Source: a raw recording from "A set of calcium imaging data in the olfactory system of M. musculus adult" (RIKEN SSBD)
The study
The collection images GCaMP signals by two-photon microscopy in living adult mice, at several stages of the olfactory system, comparing activity during nasal airflow (natural breathing, artificial sniffing or continuous flow) and during odors at several dilutions.

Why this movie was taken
It is one of many trials in a guaiacol/acetophenone series with periodic or continuous airflow. This one is labelled acetophenone 1:100, continuous airflow (both inferred from the file label); the odor itself may be pulsed. The cells are mitral/tufted cells of the olfactory bulb, with dendrites in glomeruli inferred; no structure is labelled in the frames. Both panels show the same 509 x 24 µm strip (0.66 µm per displayed pixel). Top, gray: GCaMP fluorescence, fixed contrast, lightly smoothed. Bottom: dF/F against the mean of 47-52 s, blurred by 4 µm; black no change, red +30%, yellow +80%, white +150% or more, blue -25%, cyan -50%. There are 207 frames, 0.106 s apart, each the mean of 3 scans, covering 47.0-68.8 s of a 76 s recording. Stimulus times were not recorded; odor onset at about 54 s is inferred from other sampled trials. There is no breathing trace and no motion or bleaching correction, so tissue shifts can mimic signal.

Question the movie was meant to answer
Does fluorescence along the strip change around the time of odor delivery under continuous airflow and, if so, where, in which direction and for how long?

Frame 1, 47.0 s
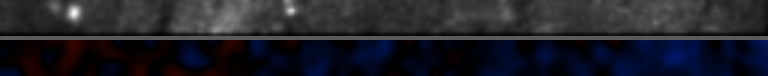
The strip probably crosses several glomeruli of the olfactory bulb, where sensory axons expressing the same odorant receptor release glutamate onto the apical dendritic tufts of mitral and tufted cells. Known work shows that these cells carry the bulb's output to cortex, while periglomerular and granule interneurons restrain them through GABA. Spikes and synaptic input admit calcium, which brightens GCaMP within a fraction of a second; decay is slower, and a fall below baseline can mean that ongoing firing is suppressed. Normally each sniff brings odor in pulses, and airflow itself can drive some sensory neurons mechanically. Continuous flow removes much of that rhythm, so the trial asks how acetophenone acts on a steadily ventilated nose.

The network is now in its pre-odor state, about 7 s before the inferred onset. Diffuse GCaMP signal fits densely packed dendrites, and two compact bright spots, about 145 µm apart, could be small somata or thick dendrites with high resting calcium or strong expression. Tissue near the spots sits patchily around or slightly above its baseline mean, while much of the rest lies modestly below it. This could be spontaneous activity, but a slight tissue shift would look similar, and one frame cannot separate them.

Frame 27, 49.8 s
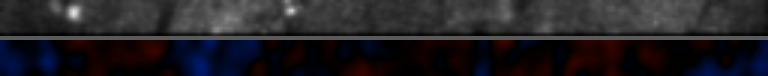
The dendrites in one patch fire together briefly before the inferred odor onset, then fall quiet again. The patch is about 60 µm wide, between the dark gap and the second bright spot. It rises by about 10% at 48.4-48.5 s, dips by 48.8 s, reaches roughly +20% at 49.3 s and is slightly below baseline by 49.8 s. A broader patch farther along is raised by only about 5% at 48.4 s and still at 48.8 s while the first dips, so the two are not locked together.

The rise stops at the patch's edges while the bright spots and gap hold position, which favors real calcium activity over a tissue shift. The size fits a mouse glomerulus, where shared sensory input, gap junctions and glutamate spillover are known to synchronize tufts. The drive is probably spontaneous bursting, perhaps by external tufted cells, or airflow-evoked sensory input.

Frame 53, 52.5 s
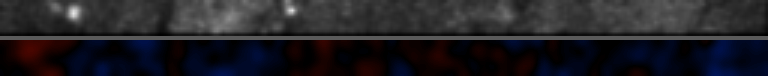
The glomerular network keeps up weak, patchy activity, still about 1.5 s before the inferred odor onset. The patch between the dark gap and the second bright spot dims further at 50.2 s, to perhaps 10% below baseline, rises slightly at 50.7-51.1 s, then returns near or just below baseline. Local GABAergic inhibition after the earlier burst could cause the dip, but much of the strip also dims at 50.1-50.2 s, so a shared drop in input or a small focus shift is equally plausible.

The dendrites of the broad far region then brighten together at 52.1 s, but only by 7-8%, about twice their usual frame-to-frame scatter, while the first patch stays slightly low. The rise starts at a dark boundary, which hints at a separately driven territory. It is gone one frame later, quick for GCaMP decay, so noise or axial tissue movement remains possible. No sustained response has begun, and any odor effect must exceed these fluctuations.

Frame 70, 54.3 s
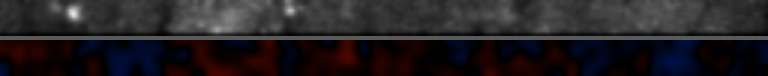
The glomerular network shows no odor response yet at 54.3 s, only about 0.3 s after the inferred onset. Odor delivery, receptor transduction and GCaMP rise could each add delay, so this does not argue against a later response.

The dendrites at the far end of the strip, beyond an oblique dark boundary, brighten weakly at 53.3-53.4 s, by about 6% on average and little more than 10% at the brightest points, and are back to baseline by 54.0 s. The rise follows that boundary while the neighbouring territory dims slightly, which fits local activity in a separate, probably glomerular, territory, although it barely exceeds the background scatter. A small bright process also sharpens there at 53.1-53.3 s; it may be active, or have drifted into focus.

The patch beside the second bright spot falls to perhaps 15% below baseline at 53.6 s, a clearer event, then recovers by 53.9-54.0 s and ends slightly raised. Only a weak rise preceded this dip, so inhibition following a burst, suggested earlier, now looks less convincing; fluctuating input or axial motion could suffice.

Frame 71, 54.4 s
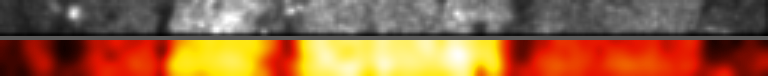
The glomerular network now switches abruptly into what is probably its acetophenone response, about 0.4 s after the inferred onset. Within one 0.1 s frame, dendrites go from near baseline to roughly +80-100% in the patch beside the second bright spot, and to about +90-150% in a neighbouring territory some 135 µm wide. That is broader than a typical mouse glomerulus (median effective diameter about 78 µm, PMC12686850), so it may hold more than one. The next territory rises only about 35-40%, the tissue before the dark gap about 30%, and the far end beyond the oblique boundary hardly at all.

These sharp steps at fixed borders fit glomeruli whose receptors differ in sensitivity to acetophenone or in onset latency by tens of milliseconds, which a single frame cannot separate; scattered light or neuropil could add to the weaker rises. The near-synchronous start suggests odor reaching many sensory neurons together, their axons then driving mitral/tufted tufts by glutamate. The structures hold position and the first bright spot barely changes, which argues against movement or a global brightness jump. This rise dwarfs every earlier fluctuation, but its persistence remains to be seen.

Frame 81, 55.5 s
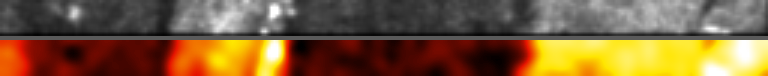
The glomerular territories now follow different response time courses. The 135 µm territory that led the response peaks near +130% at 54.5 s and falls to about +15% by 55.3 s. The broad far territory and the far end, weak in the first frame, reach about +130% and +145% or more just one frame later, so their weak start reflected a latency of about 0.1 s or less rather than low sensitivity. The tissue before the dark gap also jumps, to about +95%. The patch beside the second bright spot peaks near +145% at 54.5-54.6 s, dips to about +110%, rebounds to +130% at 55.2 s, then falls to roughly +60%.

The far territories, the near end and the tissue before the dark gap sag together at 55.0-55.1 s, recover by 55.2-55.4 s, then drop again. This second pulse, 0.6-0.7 s after the first, suggests rhythmic drive, perhaps pulsed odor delivery, residual breathing or rhythmic inhibition. The early territory's quick shutdown could reflect GABAergic inhibition or waning sensory input. Opposite changes within fixed borders argue against motion.

A compact structure beside the second bright spot brightens by 54.6 s and stays bright as its patch fades, perhaps a juxtaglomerular soma.

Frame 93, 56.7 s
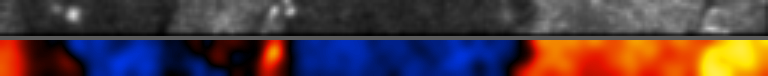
The glomerular network now combines rhythmic firing with deepening suppression. The early-responding territory slides steadily from about +10% at 55.5 s to some 15% below baseline, with no clear rhythm. The tissue between the first bright spot and the dark gap pulses once more to about +35% at 55.8 s, then sinks similarly, to about -17%. Ongoing firing is probably being silenced in both, by periglomerular or granule-cell GABA or by reduced sensory glutamate; in other mice, suppressed mitral/tufted calcium was nearly always matched by reduced glutamate input (PMC8059884).

The far territories instead surge to about +145% or more at 55.9 and 56.4 s and sag at 56.2 and 56.7 s, while the sliver at the near end pulses with them. The patch beside the second bright spot crests within about 0.1 s of them but falls sooner, with crests sinking from +90% to +65%. It ends near baseline, while the compact neighbour, probably a soma, pulses on a raised level, cresting some 0.2 s after its patch.

The beat of about 1.7 Hz matches the 0.6 s artificial-sniff interval of this series, so pulsed odor delivery is the likeliest source; residual breathing or circuit rhythm remain possible. The non-pulsing territory makes tissue motion unlikely to be the main cause.

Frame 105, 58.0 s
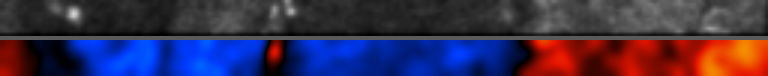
The odor-driven rhythm persists, but one glomerular patch is slipping from excitation into suppression. The dendrites beside the second bright spot still pulse, yet their crests fall from about +40% at 56.9 s to +20% at 57.6 s. Their troughs deepen from near baseline to roughly -15% at 57.4 s and -25% by 58.0 s. Growing GABAergic inhibition on top of rhythmic excitation would explain this, as would adapting sensory input. The broad far territory still crests near +130%, so odor drive has not simply ended. The early territory stays about 15% below baseline without a clear pulse.

The patch and broad far territory crest together, although the patch falls sooner. The near end and far end peak within about 0.1 s of them, at 57.1-57.2 s, a small but repeated delay. The probable soma also pulses on its falling level, dimming as its patch crests and brightening about 0.2 s later. It may receive inhibition during the patch's crest, or simply fire later in the cycle.

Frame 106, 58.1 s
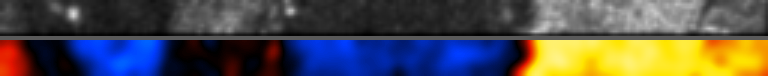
The next excitatory pulse reaches the rhythmic glomeruli, so the patch beside the second bright spot is still being driven despite its growing suppression. Within one 0.1 s frame its dendrites climb from about 25% below baseline to near zero, while the broad far territory jumps from roughly +20% to +80-100%. Their shared start, about 0.5-0.6 s after the last crest, keeps the 1.7 Hz rhythm and suggests common timed input, probably synchronous glutamate release from sensory axons. Pulses with the same timing thus ride on different baselines, which argues against complete loss of sensory input in the patch; its lower baseline could come from sustained GABAergic inhibition or from less tonic glutamate between pulses.

The far end rises less, and the near end only slightly, consistent with their later phase. The early territory and the tissue before the dark gap stay about 15-25% below baseline, so the pulse is not a global brightness or focus change. The probable soma fades slightly as its patch brightens, in keeping with its later phase; whether inhibition or later firing causes this remains open.

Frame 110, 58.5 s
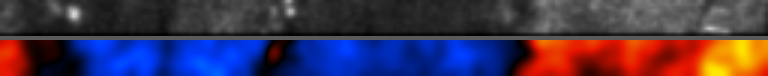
The rhythmic glomeruli complete another excitatory pulse, and the patch beside the second bright spot answers it more weakly than before. Its dendrites crest at only about +10% at 58.2 s, then fall to roughly 25% below baseline by 58.5 s. The crest has sunk since the last cycle while the trough is unchanged, so the fall from crest to trough shrinks from about 43% to 34%. Timed input still arrives over a tonic suppression, but its phasic effect is weakening, through GABAergic shunting or adapting sensory drive.

The broad far territory also crests at 58.2 s, near +125%, and drops to about +25%. The far end and near end peak about one frame later and fall more slowly, so their phase lag persists, at less than 0.1 s. The early territory stays suppressed without a pulse, so the rhythm remains glomerulus-specific.

The probable soma is now raised only by 5-10%, with little swing, so this cycle says little about its phase relative to the patch.

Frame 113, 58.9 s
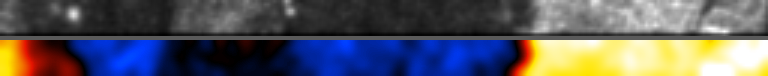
The rhythmic glomeruli receive another excitatory pulse, but the patch beside the second bright spot now barely regains its baseline. Its dendrites bottom near -25% at 58.6 s, jump to just below zero by 58.7 s, then gain only a few percent by 58.9 s. The rise so far is under 25%, against roughly 35% last cycle, so phasic drive is probably weakening further. Shunting GABAergic inhibition or receptor adaptation specific to this glomerulus could explain that, unless it still climbs.

The broad far territory leaps from about +25% to +110% in the same frame, keeping the 1.7 Hz rhythm with little loss of strength. The far end and near end continue climbing one frame longer, to about +140% and +75%, in line with a lag of less than one frame. The early territory and the tissue before the dark gap stay about 15-20% below baseline, arguing against motion.

The probable soma has faded to baseline and no longer pulses clearly.

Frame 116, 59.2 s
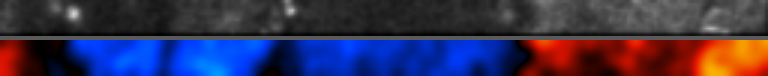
The rhythmic glomeruli drop together into their silent phase, and the patch beside the second bright spot has just completed a pulse that never clearly rose above its baseline. Its dendrites had already crested near zero at 58.9 s. They fall to about -15% at 59.0 s and -30% by 59.2 s, slightly below the last trough. Over this cycle the crest sank more than the trough, so phasic drive is probably shrinking as well as its baseline sinking. Growing shunting inhibition or sensory adaptation would fit, although resting calcium also sets a floor that compresses further falls.

The broad far territory drops from about +115% to +15% in 0.3 s, below its recent +20-25% troughs, so its firing must largely stop between pulses. The far end and near end again fall later, still about +50% and +25% by 59.2 s. The early territory stays near -20%, so motion remains unlikely. The probable soma stays near baseline, adding no support for alternation.

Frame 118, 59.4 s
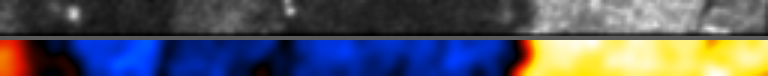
Another timed excitatory pulse reaches the rhythmic glomeruli about 0.6 s after the last, so the shared drive keeps its pace more than 5 s after the inferred onset. The dendrites of the broad far territory lead, rising from about +15% to +45% at 59.3 s and to roughly +110-140% by 59.4 s. The patch beside the second bright spot barely lifts at 59.3 s, then recovers from near -30% to about -12%. Its input is therefore still arriving, although it remains below baseline and may not have crested.

The far end and near end are still falling slightly at 59.3 s, then climb to about +105% and +45%. Opposite changes across the oblique boundary directly support their lag, which over many cycles averages only about 0.05 s. This could reflect later sensory input or slower recruitment within those glomeruli.

The early territory and the tissue between the first bright spot and the dark gap stay about 15-25% below baseline, consistent with sustained inhibition or lost sensory drive. The probable soma stays near baseline, without clear alternation.

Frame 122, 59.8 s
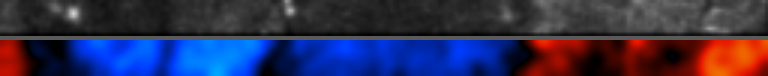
The rhythmic glomeruli empty of calcium together after this pulse, and suppression in the patch beside the second bright spot reaches its deepest point yet. The patch's dendrites crested at only about -12% at 59.4 s, then fell to roughly -35% by 59.8 s. The swing, near 20-25%, is smaller than the last two, which strengthens the case that phasic drive is shrinking as well as the baseline sinking. Sensory adaptation and shunting GABAergic inhibition remain possible.

The broad far territory still crests near +120%, but drops to about +10%, with some spots at baseline. Its troughs have sunk over several cycles, from above +40% at 56.7 s through about +20-25% to +15% and now +10%, so its firing between pulses is waning, perhaps the start of slower suppression here too.

The far end and near end crest one frame later, near +135% and +90%, and remain raised at about +40% and +20%, preserving their lag. The early territory stays near -20%, unmodulated, so motion remains an unlikely cause.

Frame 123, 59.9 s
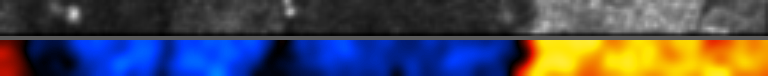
The next timed pulse reaches the rhythmic glomeruli about 0.5-0.6 s after the last, and the broad far territory answers it at nearly full strength despite its unusually low trough. Its dendrites climb within one frame from about +10-15% to +65-90%, including spots that had fallen to baseline. The deeper trough therefore did not announce weaker phasic drive here; near-synchronous glutamate release from sensory axons probably still recruits these tufts, although their crest is yet to come.

The dendrites of the patch beside the second bright spot lift only from about -35 to -40% to roughly -25 to -30%. The same beat thus still touches this glomerulus, but strong inhibition or adapted input leaves it little calcium entry.

The far end gains less, reaching about +65-70%, and the near end stays near +20-25%, consistent with their later phase. The early territory remains near -20% right up to the sharp border with the far territory, which favors glomerulus-specific input over motion.

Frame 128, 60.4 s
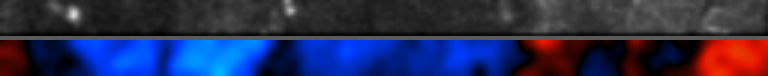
The broad far territory now falls back to its pre-odor level between pulses, although its phasic drive remains strong. Its dendrites crest near +110-120% at 60.0 s, then drop to about baseline by 60.4 s, with some spots slightly below. Its troughs have kept sinking, from about +15% to +10% and now near zero over the last three cycles, so a loss of firing between pulses gains support. Crests only slightly lower than three seconds ago make general sensory adaptation less likely; GABAergic inhibition building after each burst, or loss of a tonic odor-driven input, would fit better.

The patch beside the second bright spot lifts only to about -15 to -20% at 60.0-60.1 s and returns to roughly -35%, so its weak pulses persist near what may be a calcium floor.

The far end and near end crest at 60.1 s, near +135% and +90%, one frame after the broad far territory, and remain about +30% and +10% by 60.4 s. The early territory holds near -20%, so motion remains unlikely.

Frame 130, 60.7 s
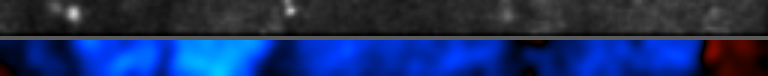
The rhythmic glomeruli miss their expected beat. Earlier pulses began every 0.6 s with little variation, so the next was due near 60.5 s, yet by 60.7 s no territory has turned upward. Either the shared drive has weakened or ended, perhaps because odor delivery stopped, or this cycle is simply longer; a delay of only 0.1-0.2 s cannot firmly decide.

Without a new pulse, the dendrites of most of the broad far territory sink from near baseline to about -15 to -20%, their first clear undershoot. They therefore still had calcium to lose at their last trough. Ongoing pre-odor activity is probably now suppressed here too, by GABAergic inhibition or lost sensory input.

The far end drains from about +30% to +7%, and the near end reaches roughly baseline, both still trailing. The patch beside the second bright spot eases only slightly, to about -39%, consistent with a calcium floor. The early territory holds near -20% and the bright spots stay in place, making motion unlikely.

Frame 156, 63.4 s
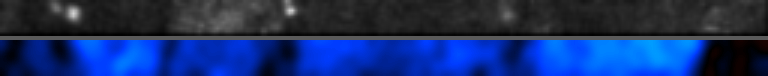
The glomerular network has probably lost its shared odor drive: no pulse appears over nearly 3 s, so the beat missed near 60.5 s was a stop rather than a long cycle. No comparable rhythm was clear before odor, and the pulses kept a nearly clockwork 0.6 s interval, so pulsed odor delivery explains it better than residual breathing, which usually varies more.

The broad far territory's dendrites instead sink from about -15 to -20% to roughly -30% by 61.2 s, then ease toward -35%. Such a lasting after-suppression in strongly driven tufts could reflect lingering GABAergic inhibition, afterhyperpolarization or adapted sensory axons supplying less tonic glutamate.

The patch beside the second bright spot does the reverse, climbing gradually from about -40% to -15% by 63.0 s and staying there. Its suppression is therefore reversible, with ongoing firing probably returning. The early territory stays near -20% and the tissue before the dark gap near -28%, while the far and near ends settle near or just below baseline. Recovery is thus glomerulus-specific, and these opposite trends argue against bleaching or motion.

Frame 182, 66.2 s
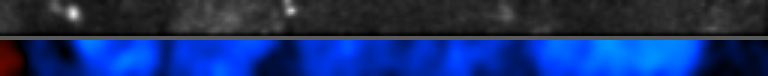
The glomerular network stays in a long after-suppression, with no sign of the odor-locked rhythm returning. The broad far territory's dendrites hold near -33%, about 6 s after their last pulse. That far outlasts GCaMP decay and ordinary spike afterhyperpolarization, so sustained GABAergic inhibition or reduced tonic sensory glutamate now looks more likely. The early territory remains near -20%, and the tissue between the first bright spot and the dark gap stays low at roughly -28%.

The patch beside the second bright spot holds its partial recovery at about -10 to -17% until 65.0 s, then slips back to around -23% by 66.2 s. Its recovery was therefore a plateau of some 2 s that is now fading, as if tonic drive returned only in part; fluctuating input or a slight focus shift could explain this small reversal.

The far end stays near baseline beside its deeply suppressed neighbour, which argues against uniform bleaching. A sliver at the near end flickers up to about +10%, possibly spontaneous activity, but movement at the strip's edge could mimic it.

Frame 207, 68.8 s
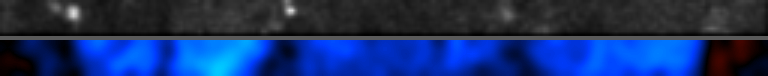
The glomerular network remains in after-suppression more than 8 s after the last pulse, but its balance has shifted. The patch beside the second bright spot sinks again, from about -23% to roughly -35 to -40% by 68.4-68.8 s, as low as just after its last odor pulse. The steady decline means that its earlier recovery has reversed, and a small fluctuation no longer suffices. With no new excitatory pulse, the cause is probably falling tonic sensory input or slow inhibition. The same rise and second fall occur in a repeat trial with the same odor and airflow, and the bright spots move by less than 1 µm, so slow drift is an unlikely cause.

The broad far territory's dendrites instead ease slightly, from near -33% to about -30%, while the early territory stays near -20%. The far and near ends merely flicker between baseline and about +10%, so uniform bleaching cannot explain the pattern.

Overall, probable acetophenone responses were glomerulus-specific: transient or rhythmic excitation for up to 6 s, then suppression that in several territories outlasts this movie.

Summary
In the olfactory bulb, sensory axons sharing one receptor excite mitral/tufted dendrites within a glomerulus, while local interneurons inhibit them. GCaMP reports the resulting calcium. The strip probably crosses several glomeruli, although none is labelled; its broadest territories exceed the typical mouse glomerulus (about 78 µm, PMC12686850) and may hold more than one.

From 47 to 54.3 s, territories showed only weak, separate fluctuations, the largest about +20%. At 54.4 s several territories brightened abruptly, probably in response to acetophenone, and the far end followed within about 0.1 s. The early territory reached about +130%, faded within about a second and sat 15% below baseline by 56.7 s, later 20%. The tissue before the dark gap jumped to +95%, pulsed until about 56 s, then sank to -28%. The broad far territory and far end pulsed about 1.7 times per second to roughly +115-150% or more, and the near end pulsed more weakly. The patch beside the second bright spot pulsed too, but sank from excitation to about -39% by 60.7 s.

Pulsing stopped after the 60.0-60.1 s crests. The broad far territory then fell to about -34% and remained near -30% at 68.8 s, while the patch partly recovered from 63 to 65 s and sank again.

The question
Yes: fluorescence changes around the inferred odor time, with a direction and duration specific to each territory. The 54.4 s frame shows the onset and 55.5 s the divergence. At 58.9 and 59.9 s, strong excitation sits beside suppression across a fixed border. Excitation lasts about 1 s in the early territory, under 2 s before the dark gap, about 4 s in the patch and 6 s in the far territories. Suppression lasts from about 56 s in the early territory, and from 60.7 s in the broad far territory, to the end at 68.8 s.

The movie answers this well for this odor. A repeat trial with the same odor and airflow reproduces each territory's course, including the patch's partial recovery, and starts from nearly the same baselines, so drift or bleaching cannot be the main cause of the suppression. Guaiacol under continuous flow gives a different map, in which the early territory pulses throughout. Without stimulus times or an odor-free trial, the link to acetophenone is still inferred. Depths of suppression cannot be compared between territories, because the detector offset was not subtracted.

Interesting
1. A rhythm persists despite continuous airflow, with intervals of 0.60 s varying by only about 0.02 s. It is absent before and after odor, keeps the same timing after onset in the repeat trial and matches the artificial-sniff interval of the periodic trials. Pulsed odor delivery is therefore the likeliest source, and breathing unlikely. The far end lags the broad far territory by only about 0.05 s. Record airflow, respiration and odor concentration together, then vary the pulse rate.

2. The patch's crests sink faster than its troughs, so its swing shrinks from about 57% at 57 s to 20% by 60 s. Growing GABAergic inhibition or sensory adaptation could do this, though a calcium floor would also compress the swing: the patch stops near -40% both at 60.7 s and again at 68.6 s. I am sure of the trend, unsure of the mechanism. Image sensory axon terminals alongside mitral/tufted dendrites, and block GABA receptors locally.

3. Suppression outlasts the rhythm by over 8 s in the broad far territory but is absent at the adjoining far end. Lasting inhibition or reduced tonic input could explain it; in other mice, suppressed mitral/tufted calcium was nearly always accompanied by reduced glutamate input (PMC8059884), so inhibition of the mitral/tufted cells should not be assumed. Confidence in the suppression is high, in its cause low. Image glutamate and calcium together in these glomeruli, with odor-free trials.

